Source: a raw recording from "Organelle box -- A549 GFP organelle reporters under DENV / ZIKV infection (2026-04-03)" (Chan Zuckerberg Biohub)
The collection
Live A549 human lung adenocarcinoma cells, each well carrying one GFP-tagged organelle marker, were imaged in 3D every 6 h on a spinning-disk confocal, either uninfected (two wells) or infected with Dengue or Zika virus. It allows organelle markers and cell appearance to be compared across conditions. Nobody chose this field for what it shows.

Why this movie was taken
It is one uninfected control field, from well B3, for the PNPLA2 marker; well A3 is the other control. Left: GFP-tagged PNPLA2, a marker for lipid droplets, as a maximum projection that may not span the full cell depth (reduced in size, gamma 0.7, fixed contrast; the brightest parts can saturate). Right: the same field in label-free phase, one plane, reconstructed from brightfield. Scale 0.352 µm per pixel, so each panel is about 210 µm wide. There are only four frames, at 0, 6, 12 and 18 h after the first, so cells can move, divide or detach unseen between them. Bleaching, drift and focus are not corrected. Virtual-stain nucleus and membrane channels are not shown.

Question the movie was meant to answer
Without virus, what do the PNPLA2 signal and the cells' number, shape and position look like over 18 h, and does anything change?

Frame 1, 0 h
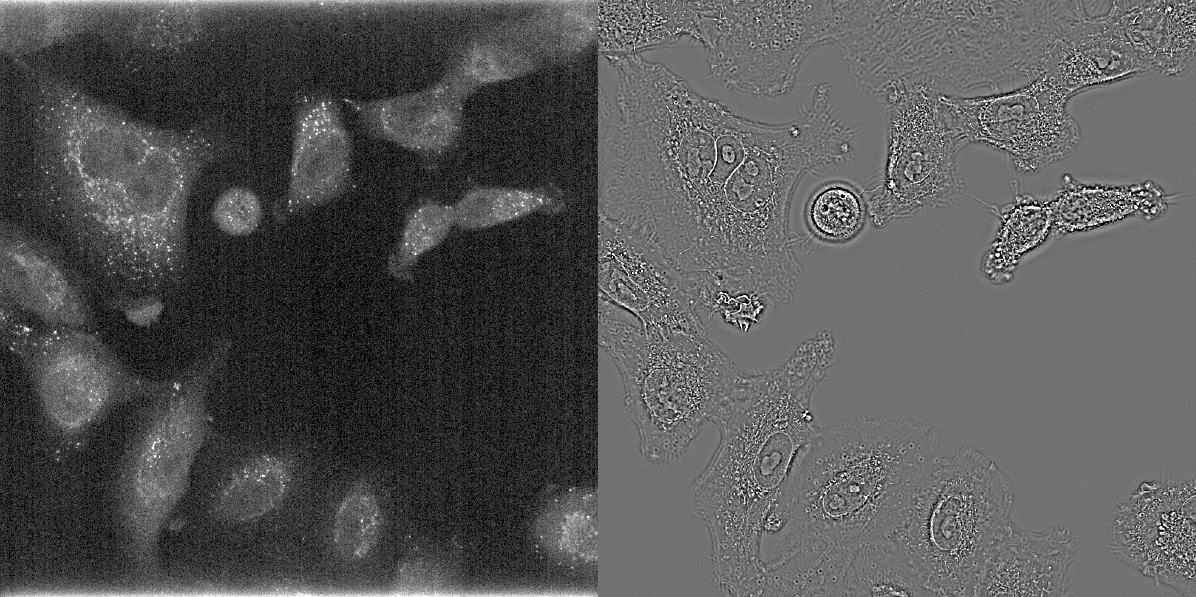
A549 cells store spare fatty acids as triglyceride in lipid droplets, and PNPLA2 (ATGL) is the lipase that starts releasing them. From other work, PNPLA2 needs GBF1 and COPI to reach droplets [PMC3138737]; ABHD5 activates it there and G0S2 restrains it [PMC7316345], so its puncta mark enzyme location, not lipolysis rate. Dengue and Zika are known to remodel lipid metabolism [PMC9667116], and this uninfected field asks how much the droplets and cells change on their own over 18 h.

The cells are now a sparse, mostly well-attached population of about 18, spread thinly around open substrate. PNPLA2 lies in small puncta, probably droplets, over a diffuse haze that may be enzyme off droplets, out-of-focus signal or autofluorescence. Puncta differ between neighbours: one very large cell, with what look like two or three nuclei, packs them around its nuclear region and scatters more toward one margin, while others carry few. Such variation is plausible from differences in lipid supply, cell cycle or tag expression.

One cell beside it, about 16 µm across, is rounded, shows no nuclear outline and is held by fine fibres to its neighbours; its PNPLA2 haze runs through the centre with a few puncta. It is probably in mitosis, though a loosening cell could look alike. Two compact cells joined by a narrow neck, with blebs at their far ends, are probably recent daughters. A crumpled patch with diffuse signal and no clear puncta, at the large cell's margin, may be a ruffled, folding edge or a cell remnant.

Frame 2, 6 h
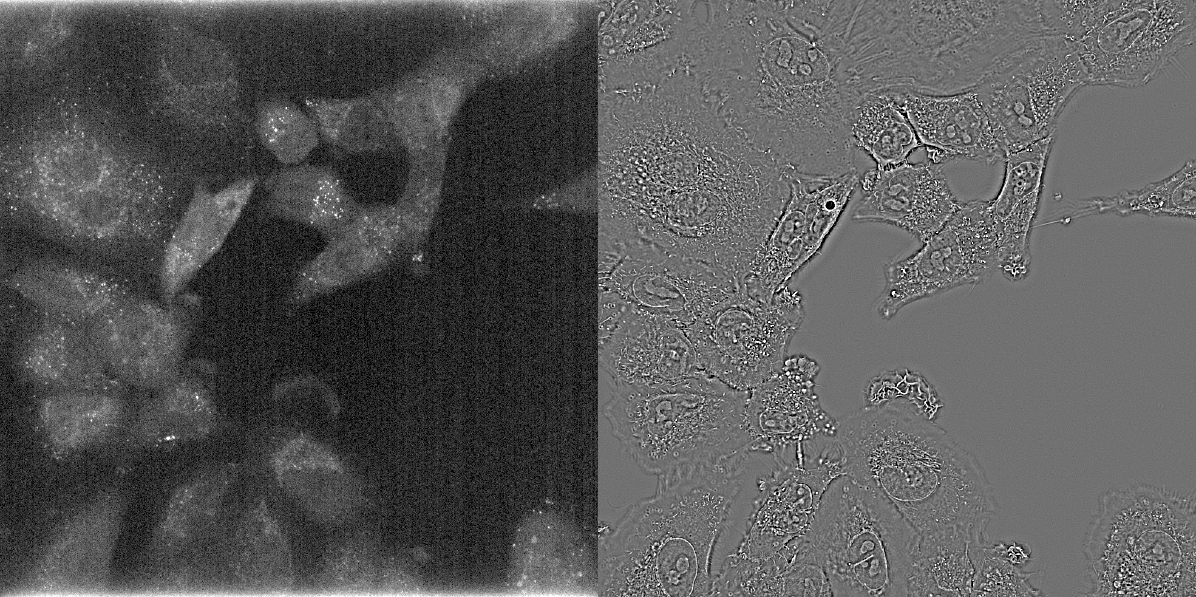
The A549 cells have rearranged and become more crowded, with about 26 cell bodies where there were 18 and more of them filling the left side. A tight group of six now borders the open substrate near the top. The joined pair has left its place, so this group was probably assembled largely from that pair and the chain of cells already there. Eight extra cells in six hours is more than division would readily give, so cells have probably entered the field too. One cell near the far edge trails a thin process to the group, plausibly a retraction fibre left as its rear detached.

The isolated rounded cell is gone. A spindle-shaped cell or pair with more than one nuclear outline lies nearby, so the rounded cell may have divided and respread, reattached or left. A crumpled, crescent-shaped rim without clear puncta now follows the thin margin of a spread cell lower down. Its fit to that margin suggests a ruffling or folding lamella rather than a loose remnant.

PNPLA2 still marks scattered puncta, but they are sparser and dimmer in the large cell, probably the same one, where the brightest fall by over 40% while its diffuse signal does not. Lipid use or enzyme leaving droplets could explain this, and so could focus; bleaching alone fits less well. Neighbours still differ, so droplet association remains heterogeneous without virus.

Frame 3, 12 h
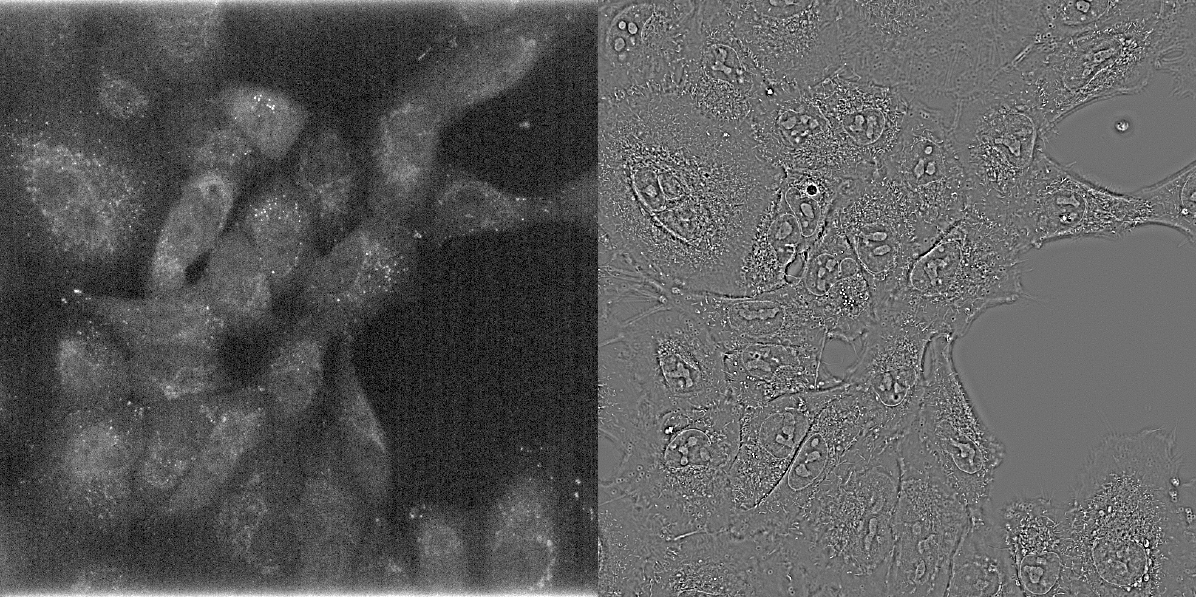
The A549 cells have closed much of the gap between the two groups, forming a nearly continuous patch with a small hole left inside; bare substrate falls from about 29% to 16% of the field. Existing cells moved and spread inward, and division probably added some, although no mitosis is caught. Along the open substrate, smooth concave margins stretch between cells. Near the far edge, a cell spans between the patch and a neighbour, suggesting adhesion under actomyosin tension, and splits the open substrate in two. The crumpled crescent is gone, as expected if a ruffled margin had flattened or drawn in, though a remnant washing away would look the same.

The spindle-shaped body is recognisable by its round inclusion, about 3.5 µm wide, which coincides with a dark spot in the PNPLA2 signal. This is probably a vacuole rather than a PNPLA2-coated droplet. Two nuclei now lie side by side in it with no clear boundary between them, so it may be two pressed daughters or one binucleate cell. Neighbours now surround it.

The large cell still carries fine PNPLA2 puncta around its nuclear region, but fewer bright ones. Across the field the number of bright puncta is about the same as at 6 h, spread over more cell area, so this interval shows no clear overall loss; diffuse signal still dominates many cells.

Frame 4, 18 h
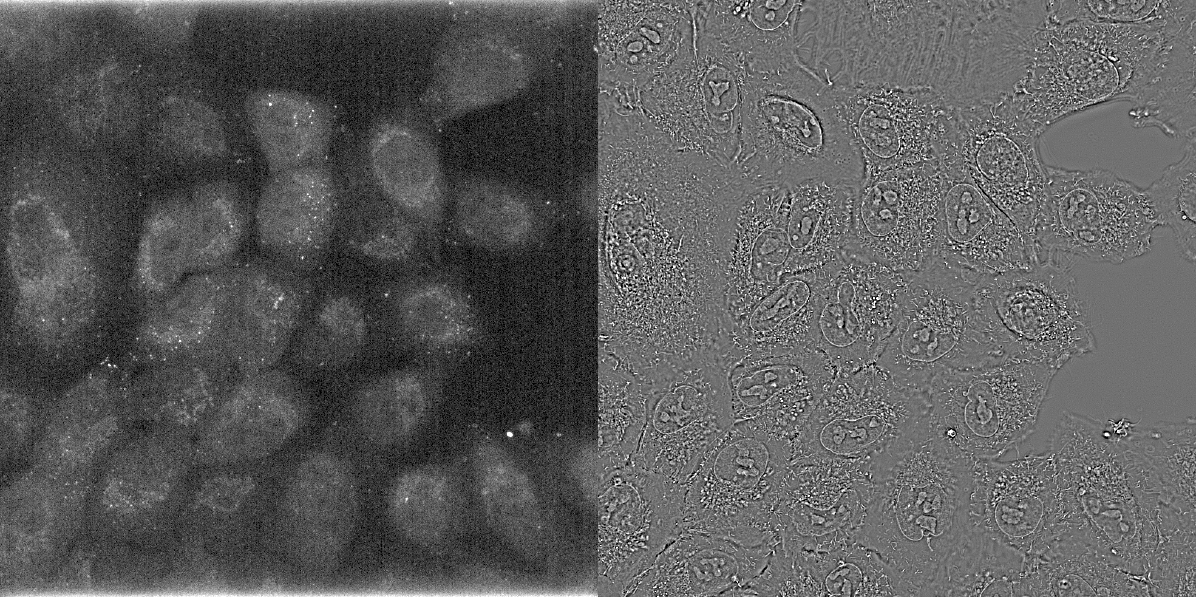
The A549 cells have spread into much of the remaining open substrate, closing the small internal hole and leaving two bare areas at the far side, together about 7% of the field. The lower cells now meet the patch, and more compact cell bodies fill the field, about 35 in all. Migration and division probably both contribute, although no mitosis is caught. The cell that bridged to the far neighbour has become shorter and broader, yet a thin sheet still joins them, so the link appears to have relaxed rather than broken. At the top, the very thin cell region still shows ridges, as in earlier frames, probably stress fibres or membrane folds.

The spindle-shaped body has broadened, with its two nuclei touching and its inclusion no longer evident, so the probable vacuole was transient or left focus. PNPLA2 lies mainly on opposite outer sides of the nuclei, as two daughters pressed together might show, but no boundary is visible and one binucleate cell remains possible. The large cell, now at the field's edge, keeps perinuclear signal with few distinct puncta.

Without virus, the population thus becomes much denser over 18 h while uneven PNPLA2 puncta persist. Bright puncta per cell area are now about 40% of the starting value, while typical diffuse signal has not fallen. Bleaching alone therefore does not readily explain the fading, but focus and crowding haze still prevent reading it as lipid loss.

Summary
A549 cells store fatty acids as triglyceride in lipid droplets, and PNPLA2 begins their release. Its puncta mark where the enzyme sits, not how fast it works. At 0 h the cells were spread thinly around open substrate, with one rounded, probably mitotic cell and one joined pair that looked newly divided. Puncta were uneven between neighbours and dense in a large, apparently multinucleate cell. By 6 h cells had gathered into denser groups, and a spindle-shaped body lay near where the rounded cell had been. It held two nuclei side by side at 12 h and broadened by 18 h. This fits daughters of the rounded cell, or one binucleate cell; no division was seen. By 12 h the groups had joined along concave, probably tension-bearing margins, and by 18 h only two bare areas remained. Migration, spreading and probably division filled the field. PNPLA2 puncta persisted, but bright ones became sparser over mostly diffuse or perinuclear signal. Crumpled patches at 0 and 6 h are more likely ruffled cell margins than dead cells.

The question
The movie answers this partly. Cell number and position clearly change without virus: visible cells rise from about 18 at 0 h to 26, 31 and 35, fastest in the first 6 h, and bare substrate falls from about 37% to 7%. Cells at the field edge make these counts approximate. Shape shifts from spread or elongated toward compact, polygonal cells, most clearly between 6 and 18 h. No widespread rounding or death appears. PNPLA2 stays heterogeneous and punctate in some cells, but bright puncta per cell area fall to about 40% of the 0 h value. Three other uninfected fields, from both wells, also end lower than they began, at about 30 to 80%, so this fading is not peculiar to this field. Whether droplets or enzyme truly declined is unresolved: diffuse signal here did not fall, so uniform bleaching alone is a poor fit, but focus, haze from crowding and incomplete depth could hide puncta.

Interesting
1. The large, apparently multinucleate cell stays spread throughout and does not visibly divide, although it ends at the field's edge. It may be a polyploid or senescent cell; its early droplet load could follow from its size. Its bright puncta fall by about 90% while its diffuse signal holds. Confidence is high that it persists, low about senescence. Nuclear staining, EdU and senescence-associated β-galactosidase would test this.

2. The spindle-shaped body carries a round inclusion at 6 and 12 h, about 3.5 µm wide, that excludes PNPLA2 and is not evident at 18 h. A vacuole or macropinosome is most likely; a large droplet lacking PNPLA2 is possible. Confidence is moderate. A neutral-lipid dye, fluorescent dextran and LAMP1, imaged every few minutes, would distinguish these; a membrane marker would show whether it is one cell or two.

3. Bright puncta become sparser as crowding increases. Density could alter lipid supply or demand, or PNPLA2 recruitment through ABHD5 and G0S2. Confidence is low, since time, imaging and density change together, and one control field that crowded as much lost few of its bright puncta. Plating at several densities, imaging only once, and co-staining lipid and PLIN2 would separate them; glycerol release with and without atglistatin would measure lipolysis.

